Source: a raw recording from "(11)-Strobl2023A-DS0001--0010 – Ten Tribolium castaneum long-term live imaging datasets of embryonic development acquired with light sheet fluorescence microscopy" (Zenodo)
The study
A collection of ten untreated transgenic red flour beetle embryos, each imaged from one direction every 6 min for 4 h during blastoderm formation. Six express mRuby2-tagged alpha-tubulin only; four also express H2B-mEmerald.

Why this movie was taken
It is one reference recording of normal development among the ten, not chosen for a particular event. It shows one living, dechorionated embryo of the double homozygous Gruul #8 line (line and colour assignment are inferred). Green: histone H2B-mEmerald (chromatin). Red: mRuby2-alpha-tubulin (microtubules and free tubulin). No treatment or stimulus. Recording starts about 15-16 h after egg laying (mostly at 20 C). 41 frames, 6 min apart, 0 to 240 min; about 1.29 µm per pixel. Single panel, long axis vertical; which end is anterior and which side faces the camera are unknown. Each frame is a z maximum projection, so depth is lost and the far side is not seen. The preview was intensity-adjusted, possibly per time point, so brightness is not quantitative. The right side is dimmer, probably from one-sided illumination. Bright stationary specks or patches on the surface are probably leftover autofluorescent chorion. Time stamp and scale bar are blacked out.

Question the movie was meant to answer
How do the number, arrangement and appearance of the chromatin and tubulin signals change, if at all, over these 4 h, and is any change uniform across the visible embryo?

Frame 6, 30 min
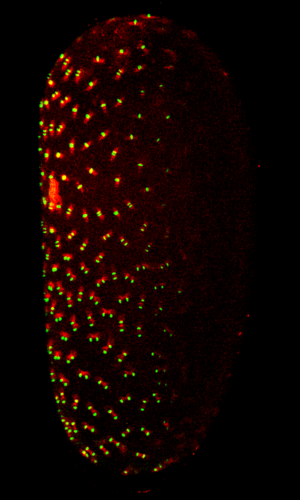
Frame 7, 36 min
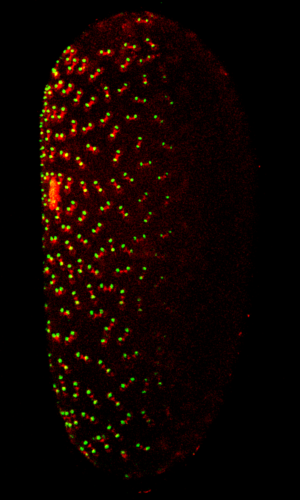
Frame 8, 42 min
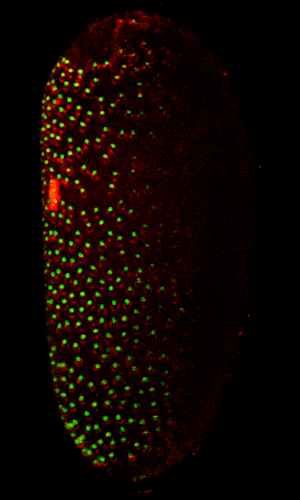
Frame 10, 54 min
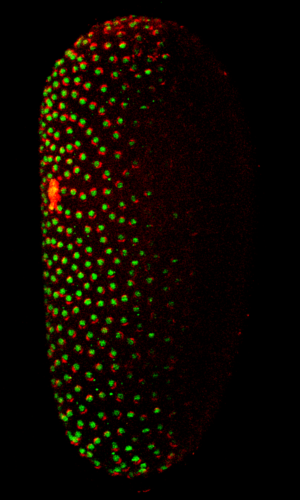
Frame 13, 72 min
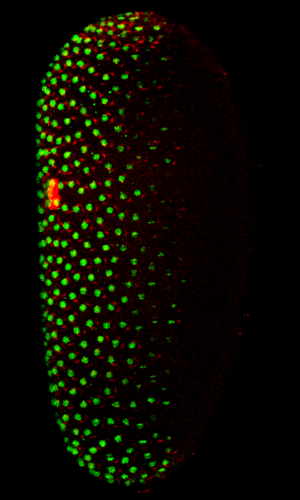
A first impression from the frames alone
Flow around mitotic exit may lose one distinct pulse, not simply weaken. Seen (with displacements from the notes): in the first cycle the layer moved toward the leading half at 24-30 min, with anaphase onset there, reversed by about 40 µm at 36 min, then moved toward the leading half again at 42 min, about 12 min after leading-half anaphase. In the second cycle no surge was evident at 96-108 min, but a movement of about 20 µm toward the leading half came by 114 min, 12-18 min after anaphase. In the third a 5-6 µm shift came by 216 min, about 18 min after anaphase. Inference: an early anaphase-linked pulse disappears, while a later one tied to telophase or early interphase survives but shrinks. Two pulses could mean two force sources, such as cortical contractility and yolk recoil, or a ringing elastic response that becomes overdamped.

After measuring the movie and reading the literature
Early nuclear surge mostly vanishes after one division
In three of four beetle embryos the back-and-forth lurch of the nuclear sheet around chromosome separation almost disappears between the first and second filmed divisions (in the fourth it halves), while a later lurch remains.

Before cells form, the beetle egg is one large cell whose nuclei sit in a sheet under the surface and divide in near-synchrony, one half slightly ahead. The question was whether the sheet's lurches at division simply fade, or whether one particular movement is lost.

The limits come first. The film samples every 6 min and the first-cycle sheet reverses every frame, so its true amplitude and phase are unknown. No force, yolk or perturbation test was possible. Which early swing counts as 'the late pulse' depends on the anaphase time to within one frame.

Dense matching confirms the reader's description. The egg did not shift along its axis. In the first filmed division of DS0010 the middle of the sheet moved 21 µm towards the leading half as that half entered anaphase, 40 µm back, then 43 µm forward. In the second division nothing above about 2 px happened around anaphase; a 22 µm excursion came 12-18 min after it and recoiled. In the third only 4-7 µm remained at that delay. Artificial shifts are recovered on the very frame pairs where no pulse was found, and neighbouring columns agree, so projection or tracking is an unlikely source.

Across embryos, early movement relative to late fell from the first to the second division in 4 of 4: nearly to nothing in three (DS0010, DS0007, DS0008), by about half in DS0009, which keeps a backward swing. The late step did not fall in DS0008 or DS0009, halved in DS0010 and fell to a third in DS0007. In DS0009, where the opposite image half leads, the late excursion reverses with it. Against a neat two-pulse story, DS0008 and DS0009 already swing before their first anaphase, the first anaphase step in DS0009 runs away from the leading half, and DS0007 could be a delayed, weakened copy.

Uniform weakening therefore fits poorly in three of four embryos, and I put selective loss at about 65%. A passive ringing sheet is harder to dismiss: the fits are inconclusive, although a 12 min rest followed by a sharp step suggests a later drive. Two separate drives is inference, about 35%.

The late movement is a known kind. In Drosophila, nuclei move towards earlier-dividing poles after anaphase and partly return, and two collective displacements per cycle have been described, the early one following metaphase. The source paper uses these movies to demonstrate a transgenic line, and the passages read do not discuss movement.

What is left is a replicated beetle instance with one possibly new feature, the loss of its early part. Imaging every 30 s through the 10th and 11th divisions with a myosin reporter would decide it.

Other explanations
1. Tracking, drift or lattice artefact, about 3%. Against: fixed patch, smooth fields, three column windows agree, overlays align, synthetic shifts recovered. For: weak matches at 36>42 min and in DS0008 before anaphase.
2. A brief pulse in cycles 2-3 hidden between frames, about 12%. For: 6 min sampling. Against: it must hide in 3 embryos and two cycles.
3. One continuous oscillation of the sheet whose damping or period changes, about 25%. For: alternating signs in cycle 1, pre-anaphase swings in 2 of 4, partial reversal in DS0009 cycle 2, moderate fits. Against: quiet interval, then a sharp late step.
4. Uniform weakening of one mechanism, perhaps with a delay, about 15%. For: DS0007 (R2 0.73). Against: late step not reduced in DS0008 and DS0009; poor fits in 3 of 4.
5. Leftover pre-blastoderm cortical or cytoplasmic flow fading as nuclei crowd the surface: a form of the best explanation, untested.
6. Changed division order, about 10%. The lower half leads in both cycles 1 and 2 of main and DS0008, so order alone is not enough; in DS0007 the leading zone moves to mid-egg, which may explain its weak, regional late step.
The figures are judgements and overlap.

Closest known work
Nearest: PMC8641897 (opened at passages), Drosophila cycles 11-14: after each anaphase nuclei migrate towards the poles and partly back in one damped standing wave of about 8.8 min, modelled by attraction from earlier-divided nuclei. Same: movement towards the earlier-dividing region, then recoil. Differs: species, and no extra anaphase-time movement lost between cycles in the passages read.
PMC3813724 (opened at passages), Drosophila: two collective displacements per cycle along the long axis, one after metaphase onset and a larger one after anaphase onset. Same: two mitosis-linked movements. Differs: the early one follows metaphase; no selective loss in the passages read.
PMC10645513 (opened at passages): model of cortical flows in Drosophila cycles 4-6; different stage.
PMC9259616 (opened at passages): cricket; nuclear speed oscillates with the cycle and falls with density, but movement is not collective.
Lv et al. 2020 (yo-yo movement): not opened, known only as cited in PMC8641897.
What is left as new: the movement in Tribolium, and the reduced early part between the 10th and 11th divisions. No Tribolium paper reporting either was found, but the search covers titles and abstracts of open papers only.

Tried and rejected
A patch template at the wrong coordinates gave meaningless drift and was redone (replaced by). Frame 1>2 displacements and most DS0008 frames before 5 are unreliable and not used. Two-frame matches: 4>6, 5>7, 8>10, 18>20 and 19>21 agree with summed single steps at mid-egg; 6>8 and 7>9 are too weak in most bands and 5>8 and 17>20 fail, so they support nothing. Uniform scaling and free oscillation fits were tried and are inconclusive for the mechanism. Shifting the assumed anaphase frame by one keeps a low cycle-2 early/late ratio in main, DS0007 and DS0008 but relabels cycle-1 steps and, one frame later, makes the DS0009 cycle-2 early movement as large as its late one. Sideways jumps of 4-7 px are nearly uniform along the egg, probably roll or shift of the egg, and are not part of the effect. Projection: a maximum projection can foreshorten movement near the poles and limb but cannot create a smooth shift along the axis that reverses; limb-side and front columns agree within a few px. Band averaging lowers local peaks but does not change signs. Yolk was not measured; the dim side and tubulin channel were not used; tubulin-only siblings were not opened.

